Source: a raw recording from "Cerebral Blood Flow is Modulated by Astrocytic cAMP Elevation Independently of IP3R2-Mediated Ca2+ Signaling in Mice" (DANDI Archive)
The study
The authors express bPAC, a bacterial enzyme that makes cAMP under blue light, in mouse cortical astrocytes by AAV, and ask whether a rise in astrocyte cAMP changes vessel diameter and whether this needs calcium release through IP3R2. Astrocyte cAMP, astrocyte calcium or labelled plasma was imaged; controls, IP3R2 knockouts, startle and whisker stimulation serve as comparisons.

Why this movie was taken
It is one of several recordings of astrocyte cAMP around a blue-light pulse, not chosen for what it shows and possibly uneventful. Male bPAC mouse, about 11 weeks, ketamine-xylazine; somatosensory cortex from above, one-photon macroscope. Left: Pink Flamindo fluorescence in astrocytes (brighter when cAMP rises); vessels are dark, single cells unresolved. Right: smoothed change from the first 18 s (mid-grey none, white +15.5%, black -15.5%). Blue light 18.9 to 19.9 s; the even flash then is light leak. Clip 0 to 119.2 s, 150 frames, each averaging 4 raw frames (0.8 s apart). Blood volume, movement and bleaching also alter brightness; none was corrected. Scale not recorded; the view may be rotated or mirrored.

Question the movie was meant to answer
Does fluorescence over the cortex change after the blue-light pulse, and if so in which direction, when and where?

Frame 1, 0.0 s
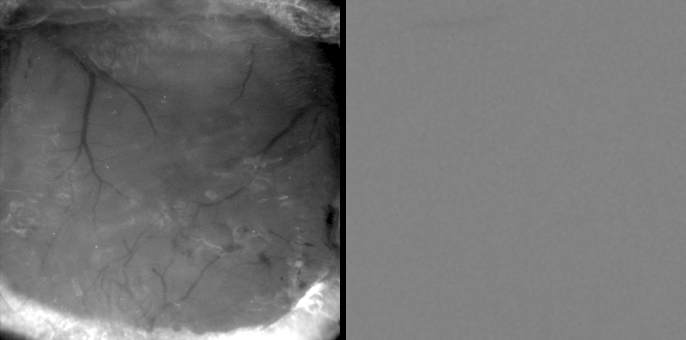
The cortical astrocytes are at rest here, in the baseline before the light pulse. They form a continuous sheet of bushy cells whose endfeet wrap the brain's vessels, so they sit between neurons and blood supply. Their cAMP normally rises when Gs-coupled receptors, such as those for noradrenaline, drive adenylyl cyclase, and phosphodiesterases clear it. Here bPAC bypasses the receptors: blue light will make it convert ATP to cAMP inside the astrocytes, and Pink Flamindo should brighten if cAMP rises. The wider question is whether that cAMP alters vessel diameter.

Pink Flamindo gives a diffuse glow across the cortex because the fine processes of many astrocytes blur together, while branching surface vessels stand out dark, since blood carries no sensor and haemoglobin absorbs light. The very bright rim is probably bone or tissue at the window edge rather than high cAMP.

The change map is almost uniformly mid-grey, including in the close-up, so no patch of cortex departs from its own early average. This shows stability, not how much cAMP is present. Ketamine-xylazine probably keeps noradrenergic drive low. One faint dark streak near the window's edge more likely reflects slight movement or blood volume than astrocyte signalling.

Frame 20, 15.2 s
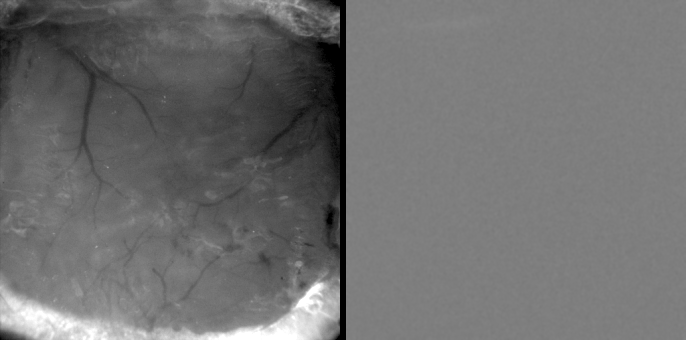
The astrocytes hold their cAMP roughly steady through these 15 s before the pulse: Pink Flamindo shows no local rise, spreading wave or brightening along vessels. The surface vessels also keep their course and apparent width, though a small diameter change could escape this view.

The map does slip very slightly and evenly from just above to just below mid-grey. A uniform, gradual loss like this is more likely sensor bleaching than every astrocyte losing cAMP together, though a small rise in blood volume could contribute. The steadiness also suggests that the light exciting Pink Flamindo is not driving bPAC appreciably, as expected for an enzyme whose flavin absorbs blue; bleaching could still hide a weak cAMP build-up.

The streak near the window's edge fades and then turns faintly bright, which supports slow tissue drift or a vessel change there. Any later response should be judged against this slight downward drift.

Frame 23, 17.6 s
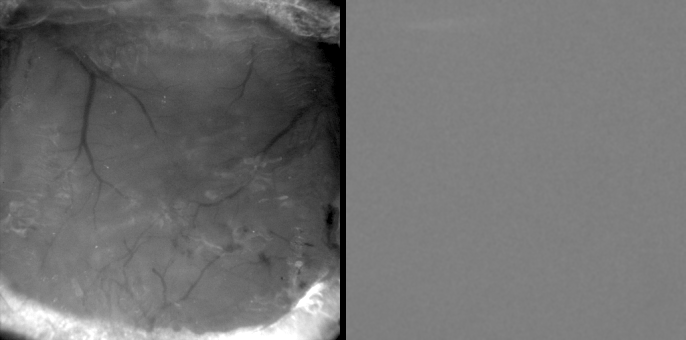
The astrocytes stay at rest in the last couple of seconds before the blue pulse. Pink Flamindo shows no patch, wave or vessel-aligned change, and the map stays close to mid-grey with only frame-to-frame flicker. cAMP production and its breakdown by phosphodiesterases are therefore probably still in balance, at least at the coarse scale of many astrocytes blurred together. The slight downward drift noted earlier does not clearly continue over so short a time, so its size and cause remain uncertain.

The surface vessels keep their branching and apparent width, and the thin bright streak near the window's edge persists, consistent with a small lasting tissue shift rather than a brief astrocyte signal.

This quiet stretch means that no visible response is already under way when the light arrives. A cAMP rise driven by bPAC would have to outlast the flash itself, because the enzyme stays active for some seconds after blue light ends, as known from other work.

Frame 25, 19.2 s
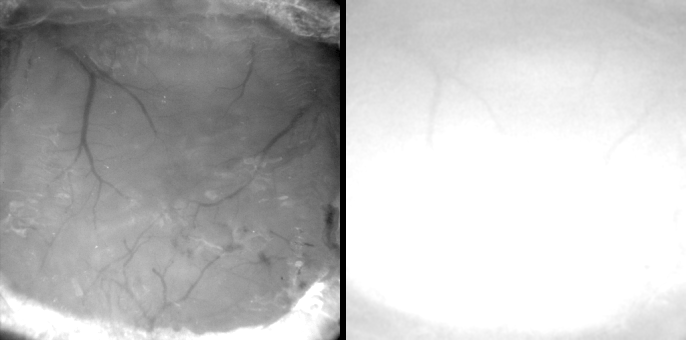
The blue pulse is on, so bPAC in the astrocytes is probably being switched on: its flavin absorbs the light and the enzyme starts turning ATP into cAMP. Fluorescence jumps by about 17% across the cortex within one frame, saturating the change map over half of it. Much of this is light leak: the same pulse lifts a control cortex by roughly 10% at this moment. The remainder may be early Pink Flamindo brightening, since in neurons cAMP made by bPAC peaks about 1.2 s after a brief flash (PMC8522238), but leak differs between mice and this frame cannot separate the two.

The bright rim rises proportionally less, since the same leak is a smaller fraction of its baseline. The larger vessels rise less than the tissue beside them, probably because haemoglobin absorbs blue light, so their appearance in the map is not evidence of dilation or constriction. Their course and width look unchanged.

The faint, even lift at 18.4 s, about 1.5% and present at the margins too, is probably the start of the leak caught at the end of that averaged frame. Any cAMP rise must be judged once the light is off.

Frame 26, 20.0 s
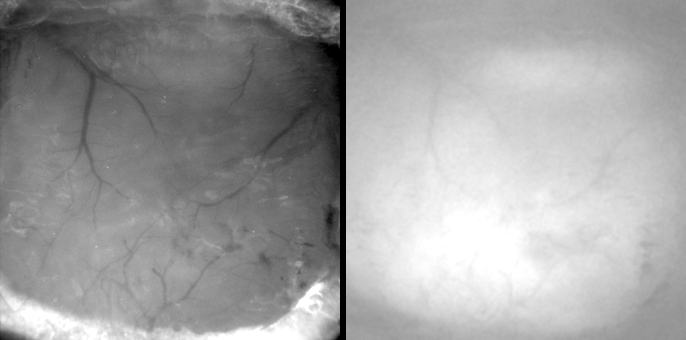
The astrocytes are probably already holding raised cAMP, although this frame may still contain the last moments of light. The blue pulse ended at about 19.9 s. Overall brightness drops sharply, as expected when the leak stops, yet the cortex stays about 11% above baseline on average, whereas a control cortex at the same moment keeps only about 3% of leftover light.

The remaining rise is uneven: strongest, near 16%, in cortex among the fine vessel branches toward the bright rim, with a weaker, separate patch on the opposite side and an irregular low area beside the strongest part. Uneven bPAC or Pink Flamindo expression, or stronger light there, could make cAMP rise more in those areas. Residual leak explains the pattern poorly: the opposite patch loses less brightness when the light stops than the cortex between it and the rim, so it is not simply where leaked light was strongest.

The larger vessels and the rim rise less, which fits either explanation. Vessel widths look unchanged, so no vascular response is visible. Persistence over the next frames would strengthen the case for cAMP.

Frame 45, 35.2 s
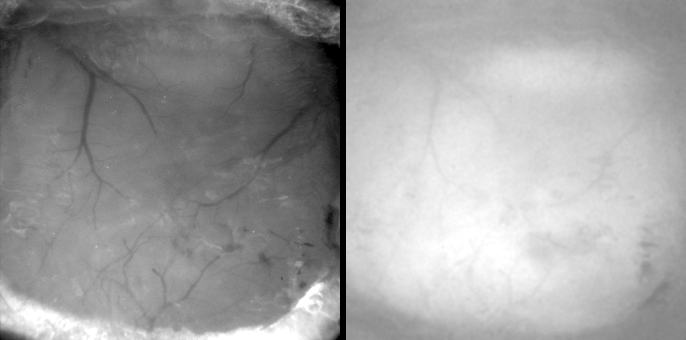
The astrocytes very probably hold raised cAMP: Pink Flamindo stays about 11% above baseline on average 15 s after the blue light ended. Leaked light vanishes with the lamp, and in a control mouse given the same pulse the cortex is back at its drifting baseline within a second, so neither leak nor lasting photoactivation of the sensor explains this plateau. In cultured cells too, blue light alone barely changes Pink Flamindo (PMC5544736).

The rise has a fast and a slow part. Most of it is present by 20.8 s, once the leak has gone; it then creeps up by nearly another point to a peak at about 25 s and stays close to that at 35 s. This fits bPAC going on making cAMP for some seconds in the dark, until phosphodiesterases balance it. The late gain is proportionally larger in the weaker areas, such as the patch opposite the rim (9.5% to almost 11%), than in the strongest cortex (about 15% throughout), so the pattern evens out slightly, without a travelling front.

The larger vessels brighten less than neighbouring tissue, as expected of sensor-free blood, and show no clear width change. Reduced blood volume could still add to the glow.

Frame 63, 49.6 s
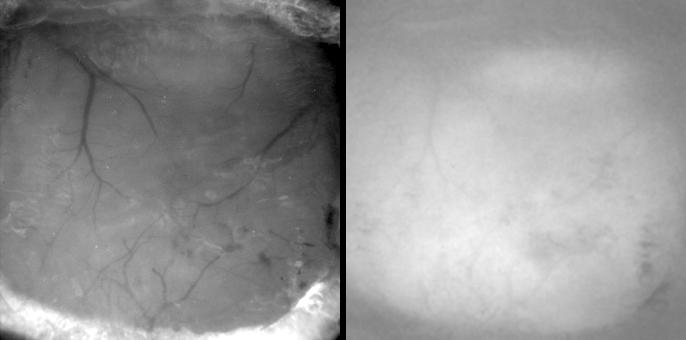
The astrocytes are probably clearing their extra cAMP slowly: after its plateau Pink Flamindo dims from about 11% above baseline at 35.2 s to 9% at 49.6 s, 30 s after the pulse. bPAC should have largely fallen back to its dark state by now (in neurons the cAMP signal after a brief flash halves in about 10 s, PMC8522238), leaving phosphodiesterases to lower cAMP.

The decline has no clear front, but it does not run at one rate. Cortex near the bright rim loses only about a sixth of its rise, the patch on the opposite side more than a quarter, and the tissue beyond that patch about half. Each region therefore appears to recover locally, with those far from the rim clearing first, rather than pass a signal along. Bleaching contributes little, since a control cortex loses about 0.7% over the same time. That control also shows no lingering glow after blue light, so sensor photoactivation is not behind the slow decay.

The larger vessels fade from the change map as the surrounding rise shrinks, while their widths look unchanged. A blood volume increase could still add to the dimming.

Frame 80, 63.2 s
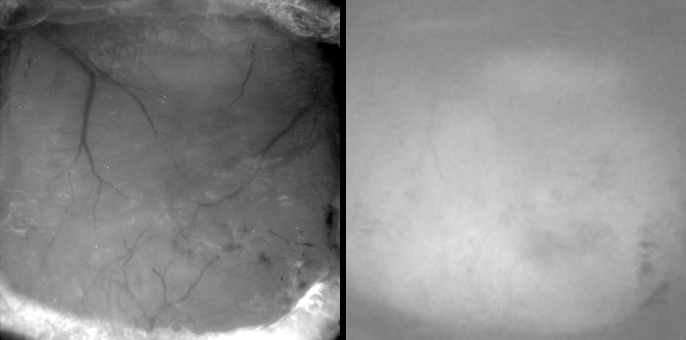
The astrocytes are probably still lowering their cAMP, and only slowly: Pink Flamindo falls from about 9% to under 7% above baseline on average, more than 40 s after the pulse. With bPAC probably now largely inactive, the pace should depend mainly on phosphodiesterases. Slow release of cAMP from the sensor is a less likely brake, because after a shorter, 200 ms pulse in the same mouse the signal is almost gone by this time.

The spatial pattern persists while it fades. Cortex among the fine branches near the bright rim stays highest, at about 10%; the separate patch on the opposite side remains distinct but has lost more than half its rise, and the tissue beyond that patch is back near mid-grey. This fits local differences in bPAC, sensor, light dose or cAMP clearance better than a signal spreading between astrocytes.

The rim and window margins darken too, but they had brightened with the cortex after the pulse, probably from scattered sensor light, so they are not a clean measure of bleaching. A control cortex loses only about 0.1% over this interval, so most of the fall is recovery from the response. The surface vessels show no clear width change.

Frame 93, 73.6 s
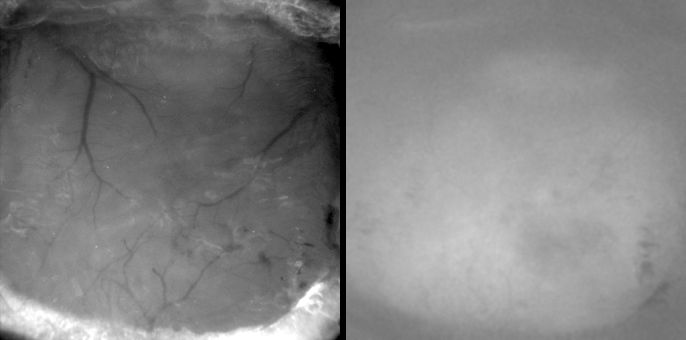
The astrocytes probably continue to bring cAMP down. Pink Flamindo falls from nearly 7% to under 5% above baseline on average through these 10 s, more than 50 s after the pulse. The fall is broad and without a moving front. It is close to a straight line rather than an exponential, as it would be if phosphodiesterases worked near their full capacity, though that is a guess and the sensor's own response could shape it too. Bleaching adds little, since a control cortex loses about 0.3% over the same time.

The areas that recover earlier now stand out. The patch opposite the bright rim is fading into its surroundings, while cortex among the fine branches stays highest. Within that cortex, the low area, irregular since the pulse, becomes a smoother, rounder dim zone beside some small vessels. Astrocytes there may carry less bPAC or sensor, or clear cAMP sooner, but more local blood could also absorb the light.

The large vessel's faint trace in the map fades steadily with the rise around it, as expected if blood simply lacks sensor. No lasting width change is visible.

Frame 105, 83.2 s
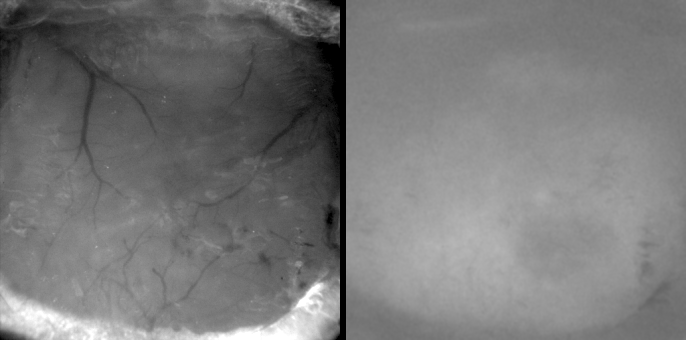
The astrocytes probably keep lowering their cAMP, since Pink Flamindo dims across the sheet without a travelling front. More than 60 s after the pulse, cortex near the bright rim is still about 5% above baseline, while the opposite patch has nearly merged with tissue at or just below mid-grey. A control cortex has drifted about 1.5% down by now, so tissue at mid-grey may still hold a little extra cAMP.

The rounded low zone beside the small vessels becomes outlined on all sides and does not clearly spread. Its contrast with the brighter cortex toward the rim falls only from about 4.5 to 4 points while both lose far more of their rise, and on its other side the contrast grows slightly. A weaker response alone, scaled down but decaying in step, would lose contrast in proportion, so this zone recovers sooner: it lost half its rise about 6 s before the cortex near the rim. A zone in the same place appears earlier, by about 45 s, when the same mouse receives a weaker pulse whose signal fades faster. The zone therefore follows the stage of recovery, which favours astrocytes there clearing cAMP faster over a chance vascular event. The small vessels show no clear widening, but a repeatable local rise in capillary blood would be unresolved.

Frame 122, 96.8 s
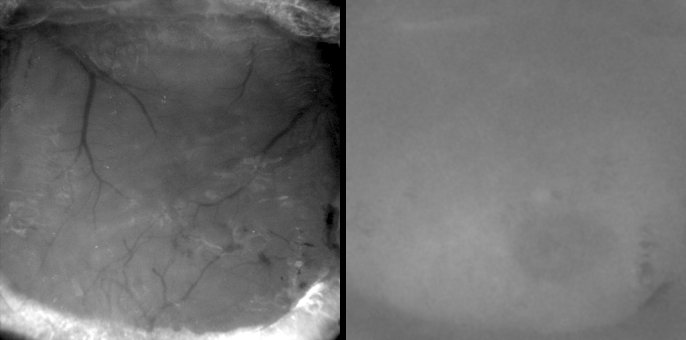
The astrocytes near the bright rim probably still hold excess cAMP almost 77 s after the blue light ended, while it continues to fall. Pink Flamindo there remains about 2% above baseline, but the patch opposite has disappeared and much of the cortex around it now lies at or slightly below mid-grey. The whole sheet dims gradually and without a front. A return to mid-grey need not mean that cAMP is back at rest: a control cortex has drifted about 2% down by this time, so the excess near the rim is probably nearer 4%, and tissue at mid-grey may keep some too.

The rounded low zone dims along with its neighbours, its edge nearly fixed, and becomes evenly dim inside, close to mid-grey. Contrast with the cortex toward the rim shrinks from about 4 to 3 points. This argues against a signal spreading between astrocytes. Its outline does not follow the visible small vessels, some of which cross it without clear widening, so a vascular cause has no direct support here. Uneven bleaching is unlikely, because a weaker pulse in the same mouse brings out the same zone far sooner. Faster local cAMP clearance remains the likeliest cause, with deeper blood filling not excluded.

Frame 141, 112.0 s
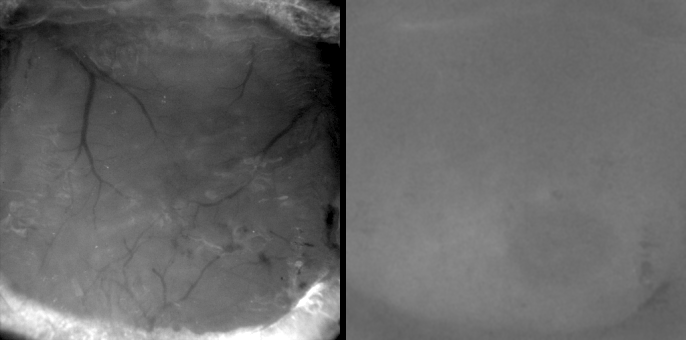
The astrocytes are probably near the end of their cAMP recovery, 92 s after the blue light ended. Pink Flamindo dims slowly and without a front, leaving cortex near the bright rim close to its early average and most of the remaining sheet about 2% below it. A control cortex has drifted down by about the same 2% at this time, so most of this sheet is probably back at rest, while astrocytes near the rim may retain roughly 2% of extra signal. Drift may differ between mice, so this remains an estimate.

The rounded low zone keeps its outline but stands out less, because its brighter neighbours now fall faster than it does: cortex near the rim loses about 2.2 points over these 15 s, the zone about 1.6. That is expected if the zone's astrocytes recovered earlier and are levelling off while their neighbours catch up. Added blood is not needed to explain this late phase, though it is not excluded. The surface vessels show no clear width change.

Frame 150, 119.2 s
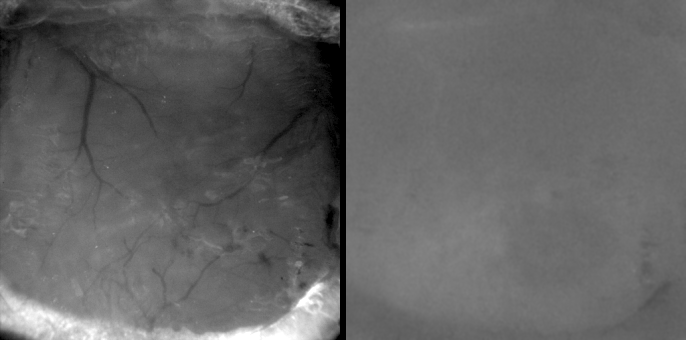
The astrocytes have probably lost most of the extra cAMP by now, 99 s after the blue light ended. Pink Flamindo dims only slightly further over these 7 s: cortex near the bright rim sits about 1% below its early average and most of the rest 2 to 3% below. A control cortex ends about 2.3% down without any response, so the sheet's deficit is probably bleaching, and only astrocytes near the rim may keep a small excess. The rounded low zone keeps its place but blends further into its fading neighbours, as expected if those astrocytes recovered earlier.

Over the whole movie, Pink Flamindo rose by about 11% within a second or two of the pulse, most strongly near the rim, peaked at about 25 s, held until about 35 s, then declined over more than a minute. No front travelled, but recovery was staggered: the far cortex lost half its rise roughly 20 s before cortex near the rim. This fits bPAC making cAMP locally wherever light reached it, followed by clearance at locally different rates. The control mouse showed no lasting rise, which argues against a direct light effect on the sensor. No surface vessel clearly changed width, but small changes would escape this view.

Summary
Cortical astrocytes touch both neurons and vessels and balance cAMP synthesis against phosphodiesterase breakdown. bPAC lets blue light raise that synthesis directly, and Pink Flamindo reports the result. From 0 to 17.6 s the astrocytes looked quiet, apart from a slight, even downward drift that was probably bleaching. Blue light then flooded the recording (19.2 s). At 20.0 s the cortex was already about 11% brighter than baseline; once the leak had gone the signal crept to a peak near 25 s and held until about 35 s. This fits astrocytes making cAMP wherever light, bPAC and sensor coincided, strongest near the bright rim and with a separate patch opposite. Pink Flamindo then dimmed almost in a straight line (49.6 to 112.0 s) without a travelling front, mainly through cAMP clearance, with cortex far from the rim recovering first. By 119.2 s most cortex lay 2 to 3% below its early average, much as a control cortex drifts without a response. Surface vessels showed no clear width change, though small changes would escape this view.

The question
Yes: fluorescence rises after the pulse. It is above baseline across the cortex at 20.0 s, strongest near the bright rim (about 15%), peaks near 25 s, remains high at 35.2 and 49.6 s, fades through 83.2 s, and is slightly below baseline at 119.2 s. Allowing for drift, half the average rise is lost about 55 s after the pulse. The 19.2 s flash is mostly leak; 20.0 s may still contain some. A control mouse given the same pulse is back at its drifting baseline by about 21 s, so leak and a lasting light effect on the sensor do not explain the rise, and cAMP made by bPAC is the likeliest cause. Exact onset is blurred by leak, and a contribution from blood volume remains possible. The control is one other animal, so the drift correction is approximate.

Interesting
1. A rounded zone within the responding cortex recovers sooner than the cortex around it, standing out by 83.2 s and still faintly present at 119.2 s. It reappears in the same place, but earlier, after a 200 ms pulse in the same mouse, so it follows the stage of recovery and is a lasting feature of this tissue. Faster cAMP clearance is likeliest; repeatable deeper blood filling is not excluded. Map bPAC, sensor and phosphodiesterases by histology, and image blood volume by reflectance.

2. The rise has a fast part, mostly complete by 20.8 s, and a small slow part peaking near 25 s. After the 200 ms pulse the peak is about two thirds as high and half is lost in about half the time. Something therefore saturates, perhaps bPAC activation or clearance by phosphodiesterases; which one is a guess. Test graded pulses, with and without phosphodiesterase inhibitors.

3. The patch opposite the rim merges with its surroundings by 96.8 s, while cortex near the rim stays raised. A smaller initial rise does not explain this alone: the rounded zone rose by about as much as the patch, yet lost half its rise about 10 s later. Regional light dose, bPAC amount or phosphodiesterase activity could set the rate. Compare decay rates across expression maps.

